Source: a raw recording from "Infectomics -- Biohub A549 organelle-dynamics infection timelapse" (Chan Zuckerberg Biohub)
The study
The archive films live A549 human lung adenocarcinoma cells carrying a fluorescent organelle reporter, in 3D over time on a label-free and light-sheet microscope (Mantis), uninfected or infected with Zika or dengue virus. With this marker there are 12 uninfected, 6 Zika and 12 dengue fields.

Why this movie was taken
It is one of many fields collected to compare organelle dynamics between conditions; it was not chosen for what it shows. Here dengue virus was added at MOI 5 (well C2). Top panel: fluorescence, green = G3BP1, a cytosolic protein that gathers in stress granules. A viral sensor (magenta) is listed, but this well shows only background there, so its cells appear to lack it; no channel reports which cells are infected. Bottom panel: label-free phase of the same field, one plane. 22 frames, 27.8 min apart, from 5 h to 14.73 h after infection (taking the archive's time as the first frame); 0.190 µm per pixel. The fluorescence is a projection that may not span the whole cell depth, shown with gamma 0.7; the brightest parts can saturate. Bleaching, drift and focus are uncorrected.

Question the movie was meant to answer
Do G3BP1 distribution and cell appearance change over these hours after dengue virus is added, and if so, when and in which cells?

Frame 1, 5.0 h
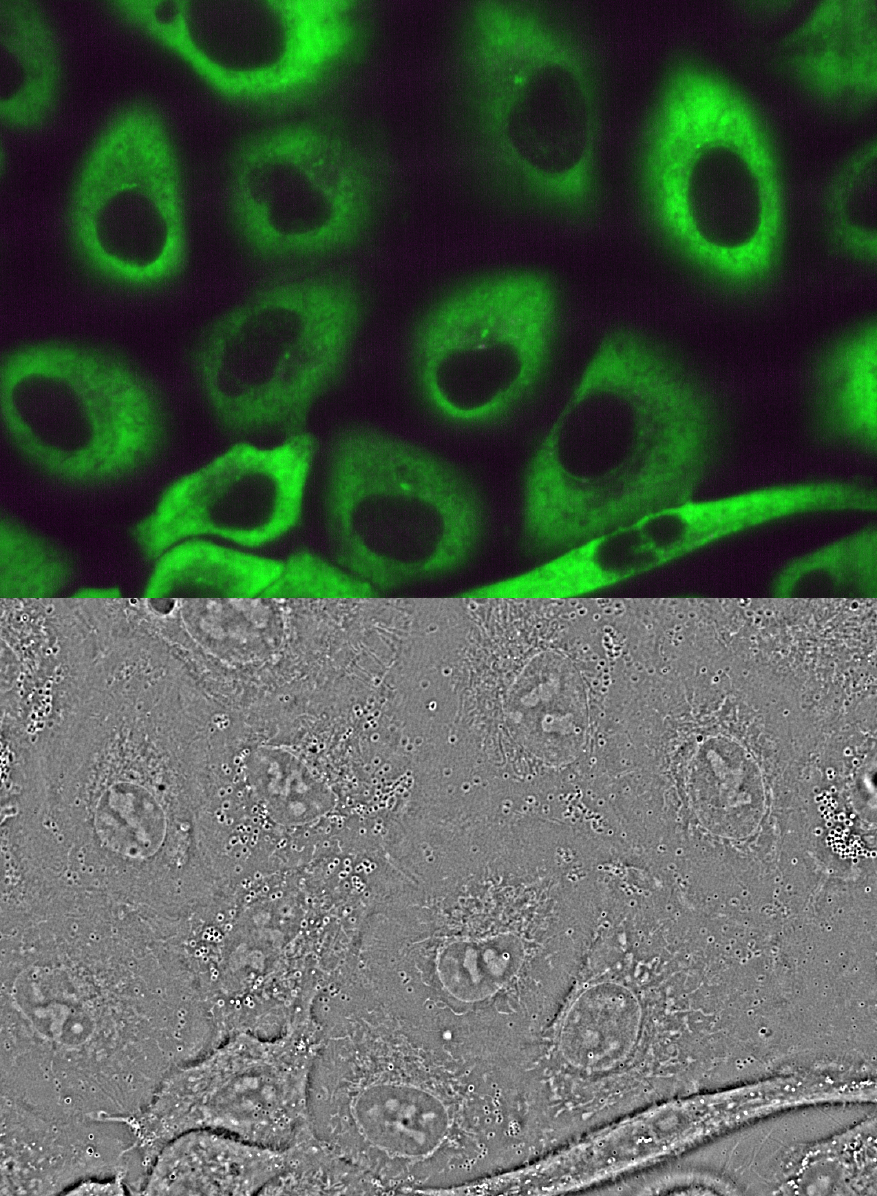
These A549 cells carry G3BP1, an RNA-binding protein that normally stays dispersed in the cytosol. When stress kinases such as PKR phosphorylate eIF2α, initiation stalls, ribosomes run off, and G3BP1 crosslinks the exposed mRNA into stress granules. Dengue virus translates and copies its RNA on remodelled ER membranes. Its double-stranded RNA can activate PKR, yet in other work flaviviruses often limit granule assembly, so infection need not produce granules.

At 5 h, the cells show no widespread granule response: G3BP1 fills the cytoplasm almost evenly and is excluded from nuclei. Its level varies between neighbours, probably through reporter expression and cell thickness, since the thin margins seen in phase look dim. A few cells hold one or several small puncta beside the nucleus; these could be small G3BP1 assemblies or autofluorescent lysosomes, and one also shows faintly in the sensor channel, favouring the latter there.

Phase, from refractive-index differences, shows intact nuclei with prominent nucleoli, filamentous organelles around them that are probably mitochondria, and refractile droplets, probably lipid, abundant in some cells. Most cells are spread flat; an elongated cell has two dark compartments, perhaps nuclear lobes or vacuoles. At this hour, entry and early viral translation would be expected, but nothing here identifies infected cells.

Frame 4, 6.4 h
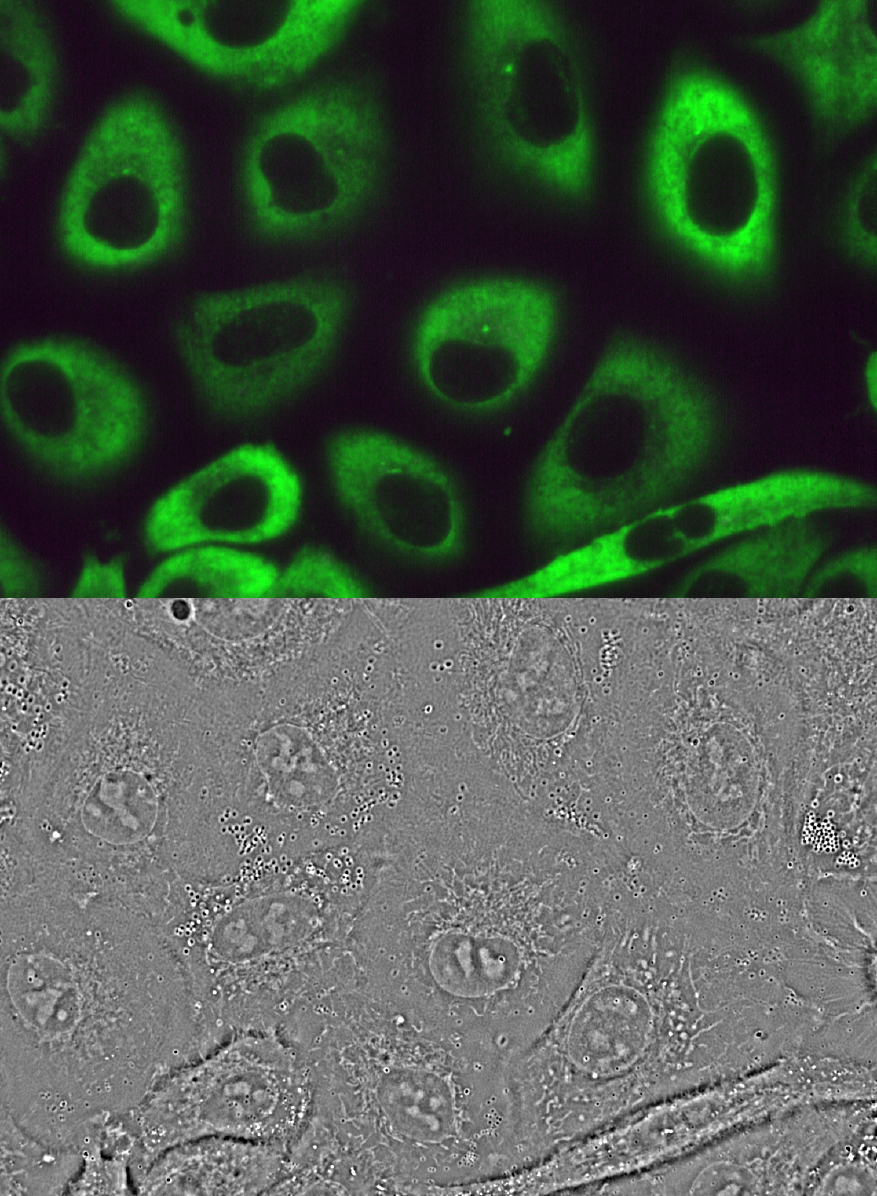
The cells keep G3BP1 dispersed through the cytosol, so no field-wide granule response has begun by 6.4 h. This fits unstalled translation, but also infection that is still too early or that suppresses granule assembly. One compact spot beside a central cell's nucleus persists through the interval without multiplying, and the tall cell above it keeps a similar spot. Neither resembles the many enlarging granules typical of an acute eIF2α-driven response, though a small stable assembly or lysosome remains possible.

The clearer changes are in adhesion and shape. The droplet-rich cell puts out a thin process by 5.5 h and has withdrawn it by 6.4 h, presumably through actin protrusion followed by contraction. At the field's edge, a bright cell pulls inward, leaving radiating threads that are probably retraction fibres. It could be migrating away, rounding for mitosis or detaching; infection cannot be inferred. Elsewhere nuclei, nucleoli and mitochondria-like filaments look intact.

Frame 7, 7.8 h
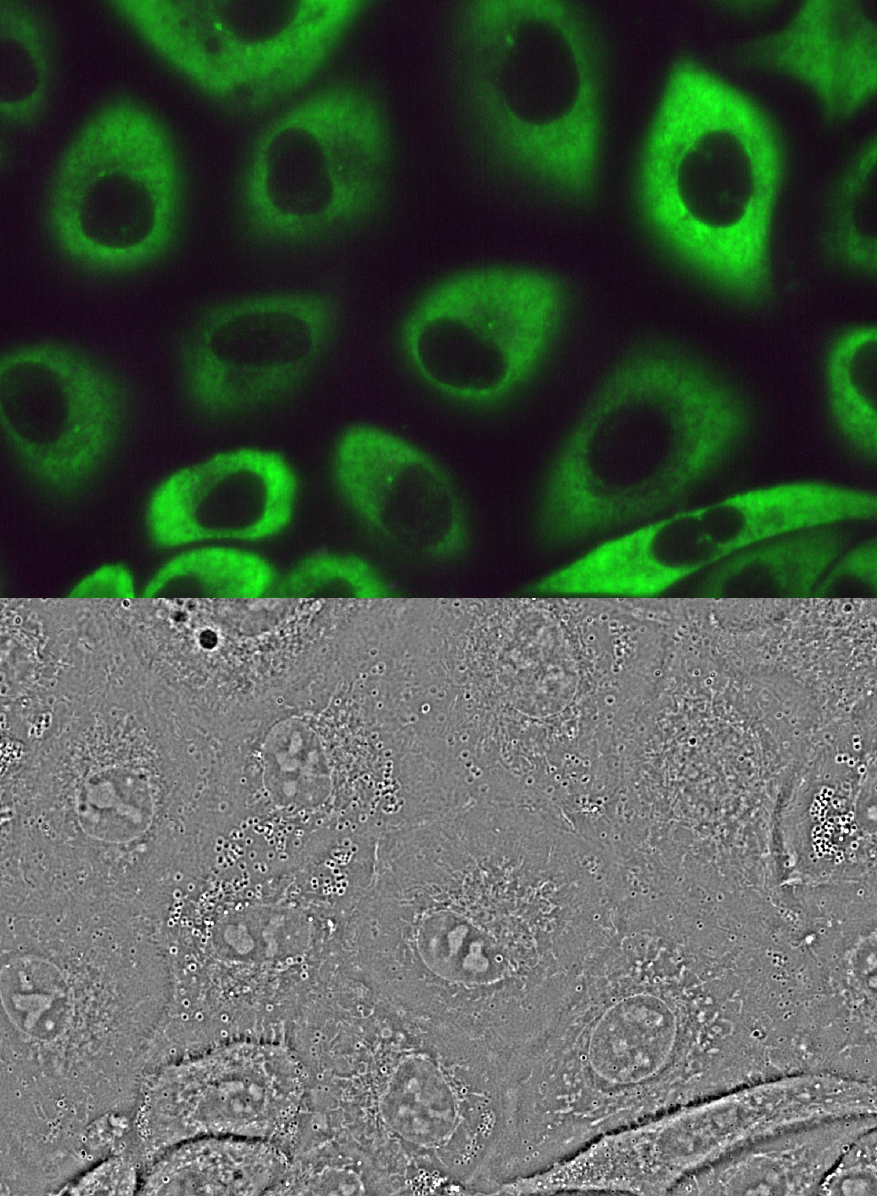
The cells still keep G3BP1 dispersed at 7.8 h, so no detectable granule response has followed viral addition. The central cell's single spot fades instead of enlarging or seeding others, which argues against a developing granule response there.

Adhesion and migration dominate. The cell that had pulled inward at the field's edge returns by 6.9 h and spreads, bringing an intact nucleus into view. The earlier suggestion of detachment now looks unlikely; it may have been migrating, or re-spreading after an unseen division. The elongated cell shortens its tail as its nucleus moves toward the opposite end, consistent with rear retraction during migration. G3BP1-bearing cytosol threads between its two dark compartments, favouring nuclear lobes over vacuoles.

The brightest cell has newly irregular nuclear margins with thin G3BP1-containing infolds, while its nucleoli and nuclear outline vanish in phase. It may be entering mitosis, although the single phase plane could simply miss its nucleus. Neither behaviour identifies infection.

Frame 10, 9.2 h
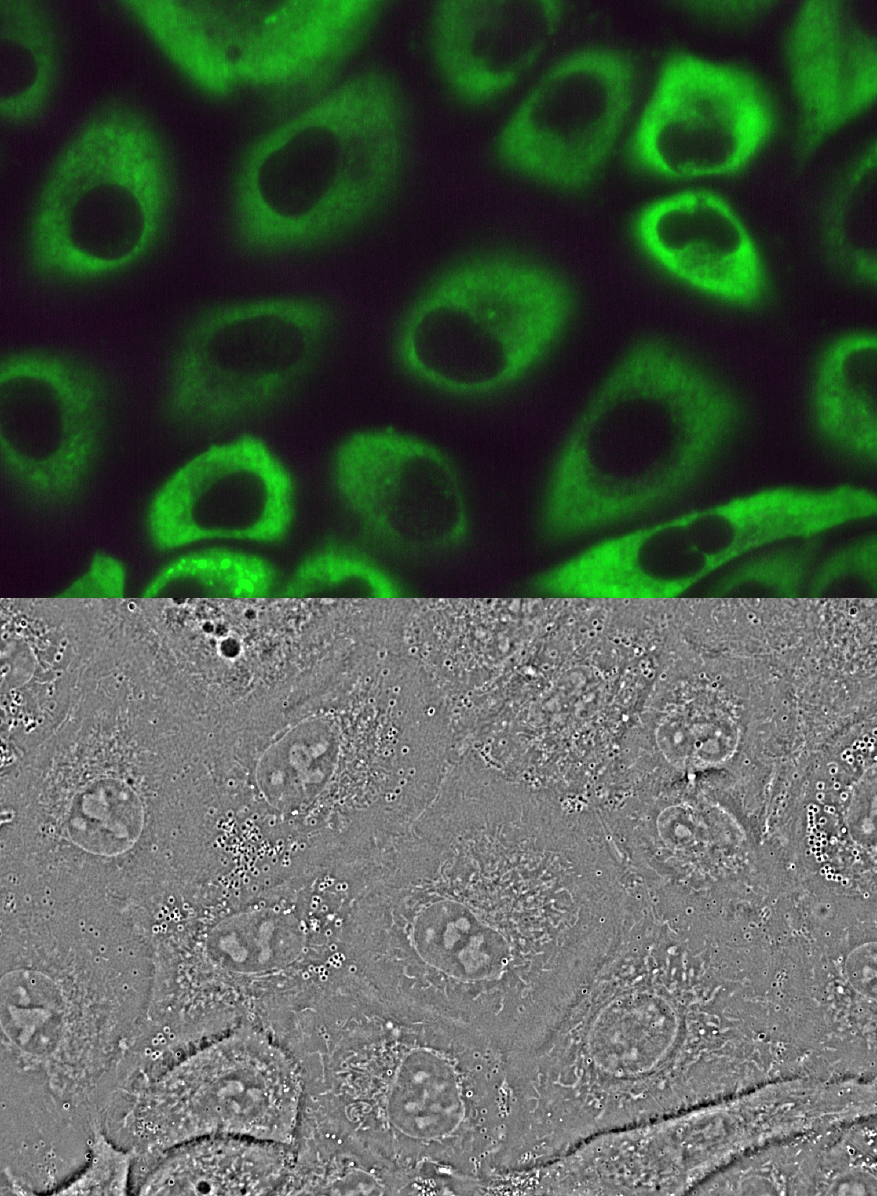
One cell at the lower edge now begins what looks like stress-granule assembly: its G3BP1 is smooth at 7.8 h, carries fine puncta by 8.2 h, condenses into many coarse, bright puncta by 8.7 h and remains strongly granular at 9.2 h. Nucleation followed by growth fits stalled translation releasing mRNA, perhaps through viral RNA activating PKR, but another stress could do the same. Its neighbours keep G3BP1 dispersed, so the trigger or threshold is cell-specific, and infection remains unproven.

Two other cells divide, confirming the suspected mitosis. The brightest cell rounds up by 8.2 h, with retraction fibres and G3BP1 excluded from a metaphase chromosome plate, and has split by 8.7 h. The tall cell loses its G3BP1-free nucleus at 8.2 h as its envelope breaks down, then is dividing at 8.7 h. Both daughter pairs flatten with nuclei re-formed, and cell-cycle progression continues without granules. The central cell's small spot brightens again, so its earlier fading was not dissolution.

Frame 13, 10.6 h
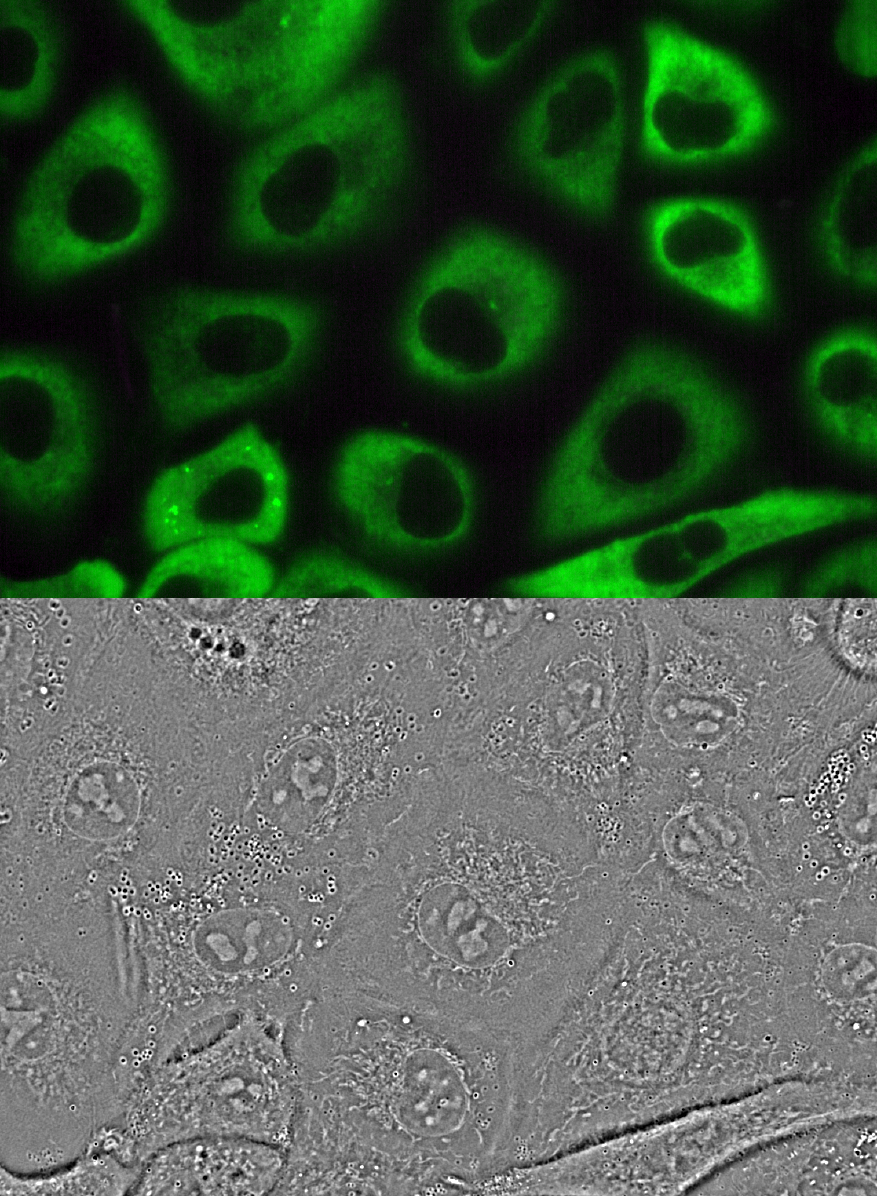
Stress-granule assembly now looks transient and asynchronous. The lower-edge cell still has granular G3BP1 at 9.6 h but returns it to an almost smooth cytosolic pool by 10.1 h, so its episode, counted from the first fine puncta at 8.2 h, lasted roughly 1.5 to 2 h. Its neighbour directly above is nearly smooth through 10.1 h, with at most a few faint puncta, then shows several bright, scattered puncta at 10.6 h, probably a second granule response. In interferon-treated, HCV-infected liver cells, granules likewise assemble and disassemble repeatedly, with eIF2α phosphorylation opposed by GADD34, a phosphatase subunit that restores translation [PMC4996823]. Something similar may operate here, but nothing here shows that either cell is infected. Most other cells keep G3BP1 dispersed, and the central cell's spot merely persists.

The bright daughters, still spread apart, smooth their infolded nuclear margins as their nuclei mature. At the upper corner, a spread cell rounds up by 10.6 h, leaving retraction fibres; mitosis or detachment could explain this. The large lower-right cell's nucleoli fade in phase, perhaps early prophase or focus, while G3BP1 remains excluded from its nucleus.

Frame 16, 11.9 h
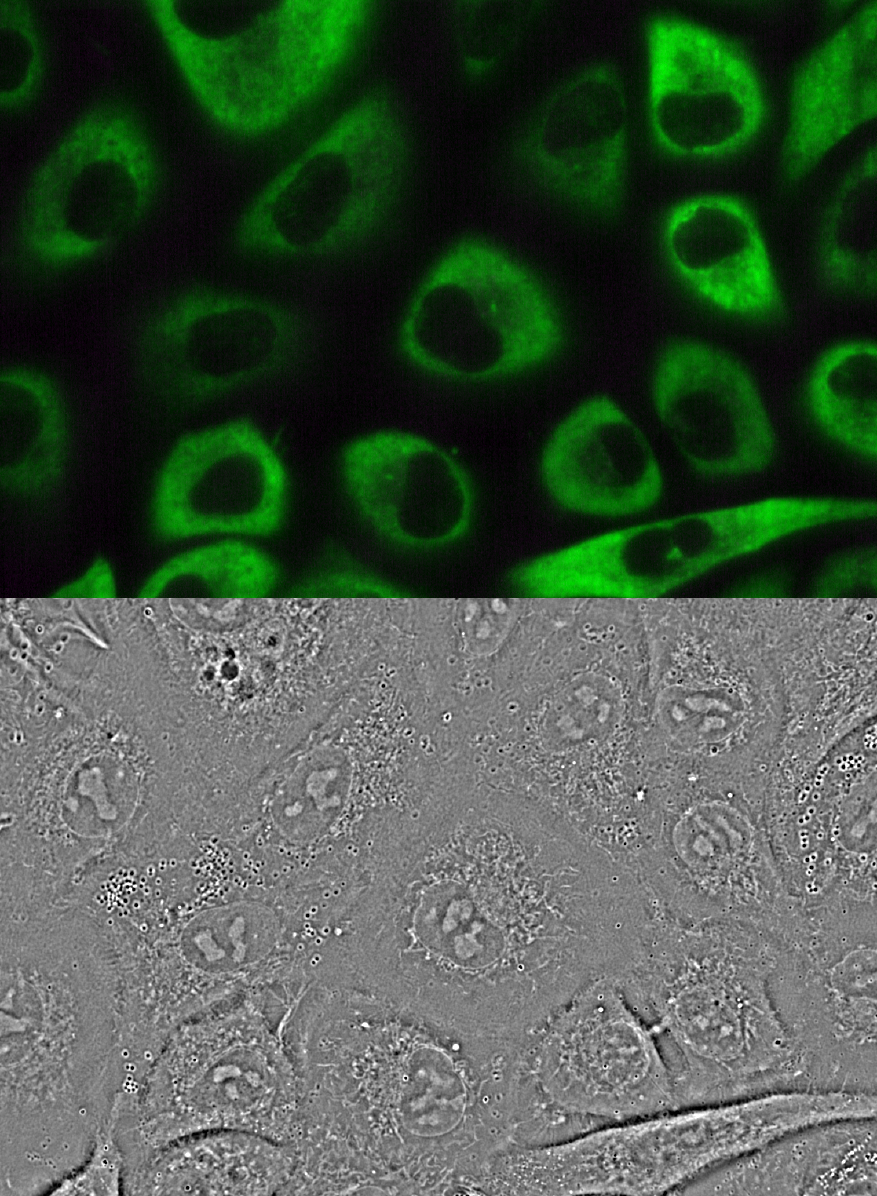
The second stress-granule response now ends like the first: the cell above the original responder keeps bright G3BP1 puncta through 11.0 h but has an almost smooth cytosol by 11.5 h, with only faint residual spots, and is smooth at 11.9 h. This episode lasted roughly an hour, somewhat less than the first, favouring reversible translational arrest over lasting aggregation. The first responder shows no second episode so far, and neither infection nor PKR activity can be read here.

The rounded corner cell re-spreads into the field by 11.0 h with smooth G3BP1, arguing against detachment, though no division was seen. By 11.9 h fine puncta mottle its cytosol, possibly the start of a weaker granule response, well away from the first two cells.

The large lower-right cell was indeed in prophase. It rounds up by 11.0 h, leaving retraction fibres, and cytosolic G3BP1 surrounds a G3BP1-poor chromosome plate. By 11.5 h it has split, and by 11.9 h its daughters are spreading, with G3BP1 increasingly excluded as their folded nuclei re-form. Division again proceeds without granules.

Between the elongated cell's nuclear lobes, G3BP1 becomes brighter, either cytosol in a cleft or a small assembly.

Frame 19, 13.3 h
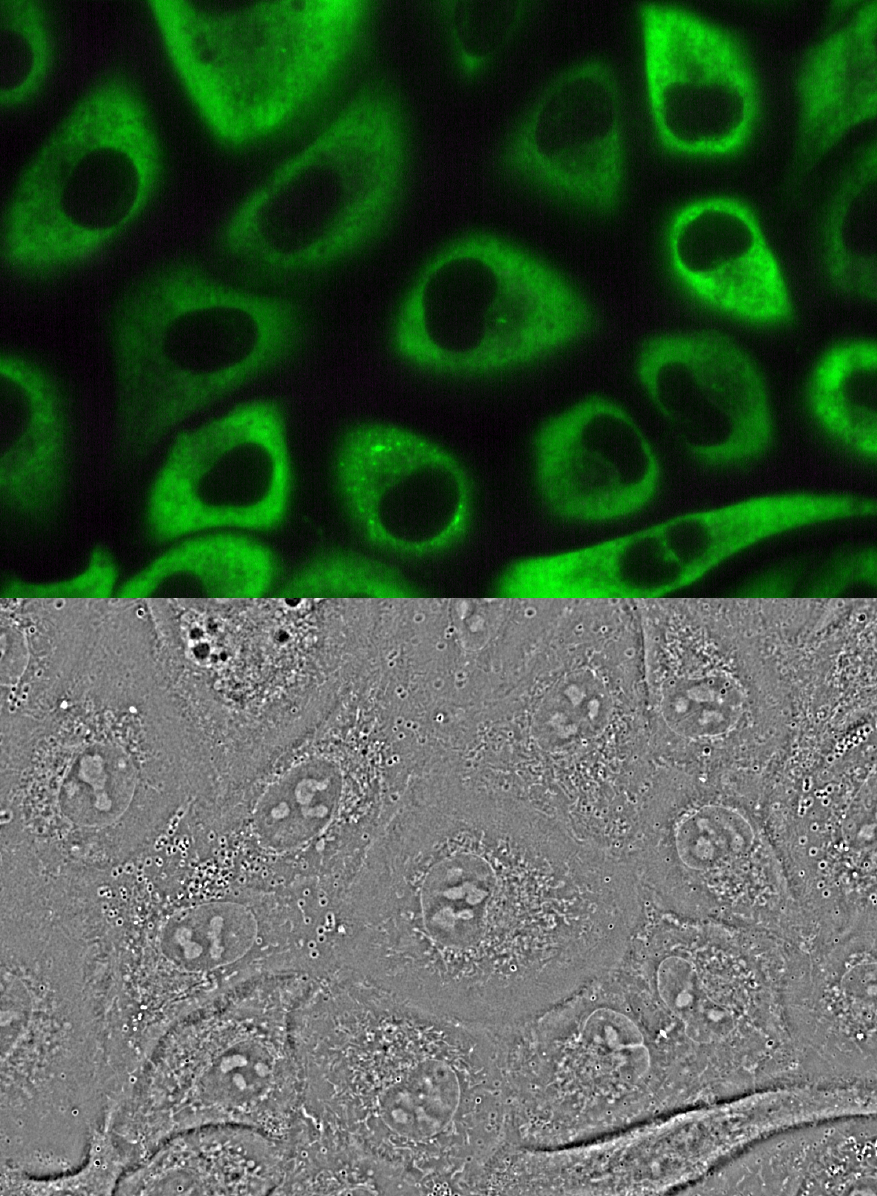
Stress-granule assembly now appears in two more cells. In the re-spread corner cell, fine G3BP1 puncta are clearest at 12.4 h, fade by 12.9 h and are almost gone by 13.3 h: a probable, weaker and brief episode. The lower-centre cell, beside the first two responders, reacts more strongly. Its G3BP1 is mostly diffuse at 11.9 h apart from a spot near the nucleus, only hints at graininess at 12.4 h, then gathers into many small puncta by 12.9 h, which are brighter and partly clustered by 13.3 h. Nucleation followed by recruitment or fusion would explain this build-up. Its nucleus and nucleoli stay intact, so the response is not overt cell death. Staggered onsets, not confined to one group of neighbours, again suggest a cell-specific trigger, possibly viral RNA, but infection remains unproven.

The recent lower-right daughters now show distinct nucleoli, while one nucleus keeps a G3BP1-lined fold. The bright dot between them, probably a midbody, remains at 13.3 h, but the taut bridge seen at 11.9 h is no longer evident, so they may have separated and left a remnant. In the elongated cell, interlobar G3BP1 becomes branched and linear, favouring cytosol in a cleft over a granule. The central spot persists without multiplying.

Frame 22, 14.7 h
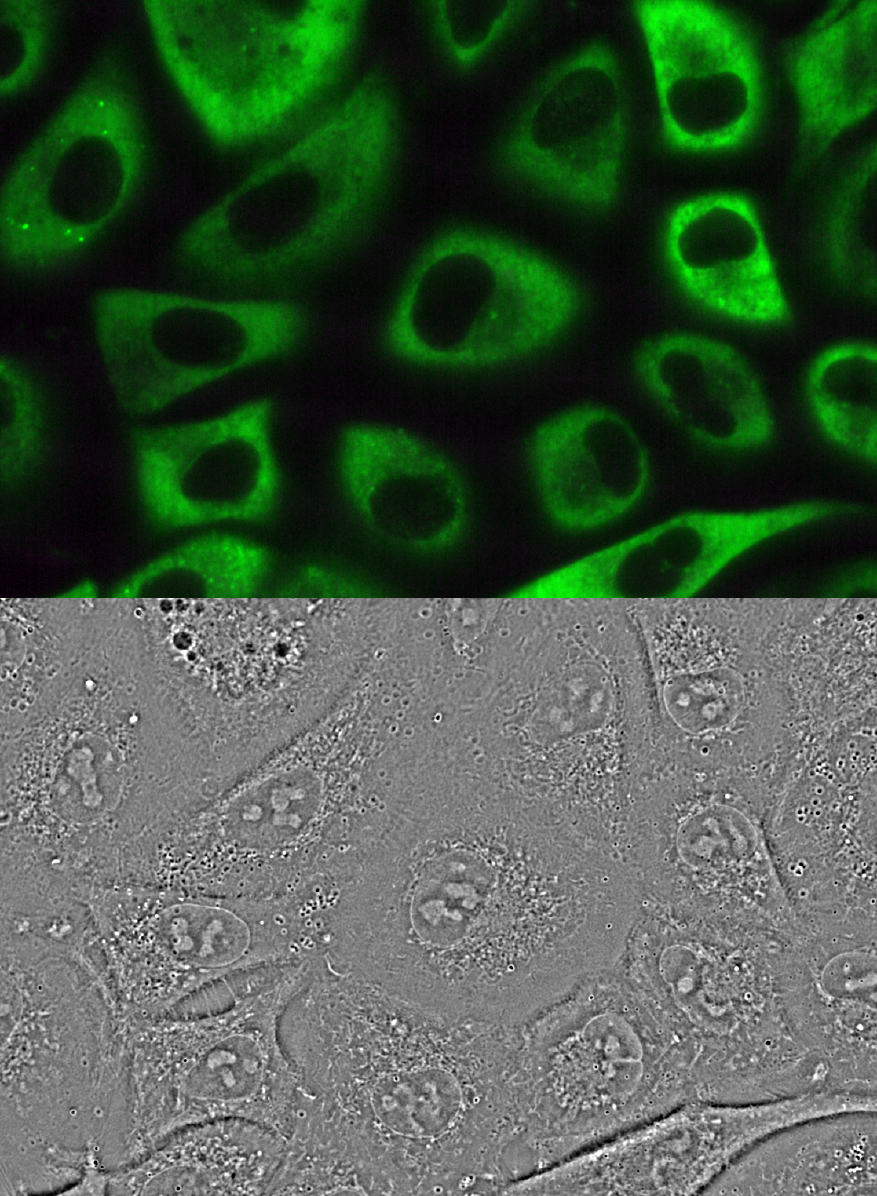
Stress-granule assembly spreads to more cells while still cycling on and off. The lower-centre responder keeps distinct G3BP1 puncta through 14.3 h, so its episode has lasted about 1.5 h or longer. At 14.7 h it still holds some puncta, fewer and dimmer; the hazier nucleus suggests the imaged depth also changed, so recovery is not established. A further cell, at the left side, is smooth at 13.3 h but holds bright, scattered puncta at 13.8 and 14.3 h, with fewer visible at 14.7 h. The lower-edge cell, probably the first responder, becomes granular again at 14.7 h, with finer puncta than at the height of its first episode. A second episode would fit repeated eIF2α phosphorylation and GADD34-driven recovery, probably with the trigger, perhaps viral RNA, persisting.

The left-middle cell and its neighbour below, the second responder, pull apart, opening a gap bridged by fine parallel threads, likely adhesion tethers or retraction fibres under contractile tension. Nuclei and nucleoli stay intact, without overt death. By the last frame, most cells still keep G3BP1 dispersed, and without an infection readout dengue cannot be named as the cause in any one cell.

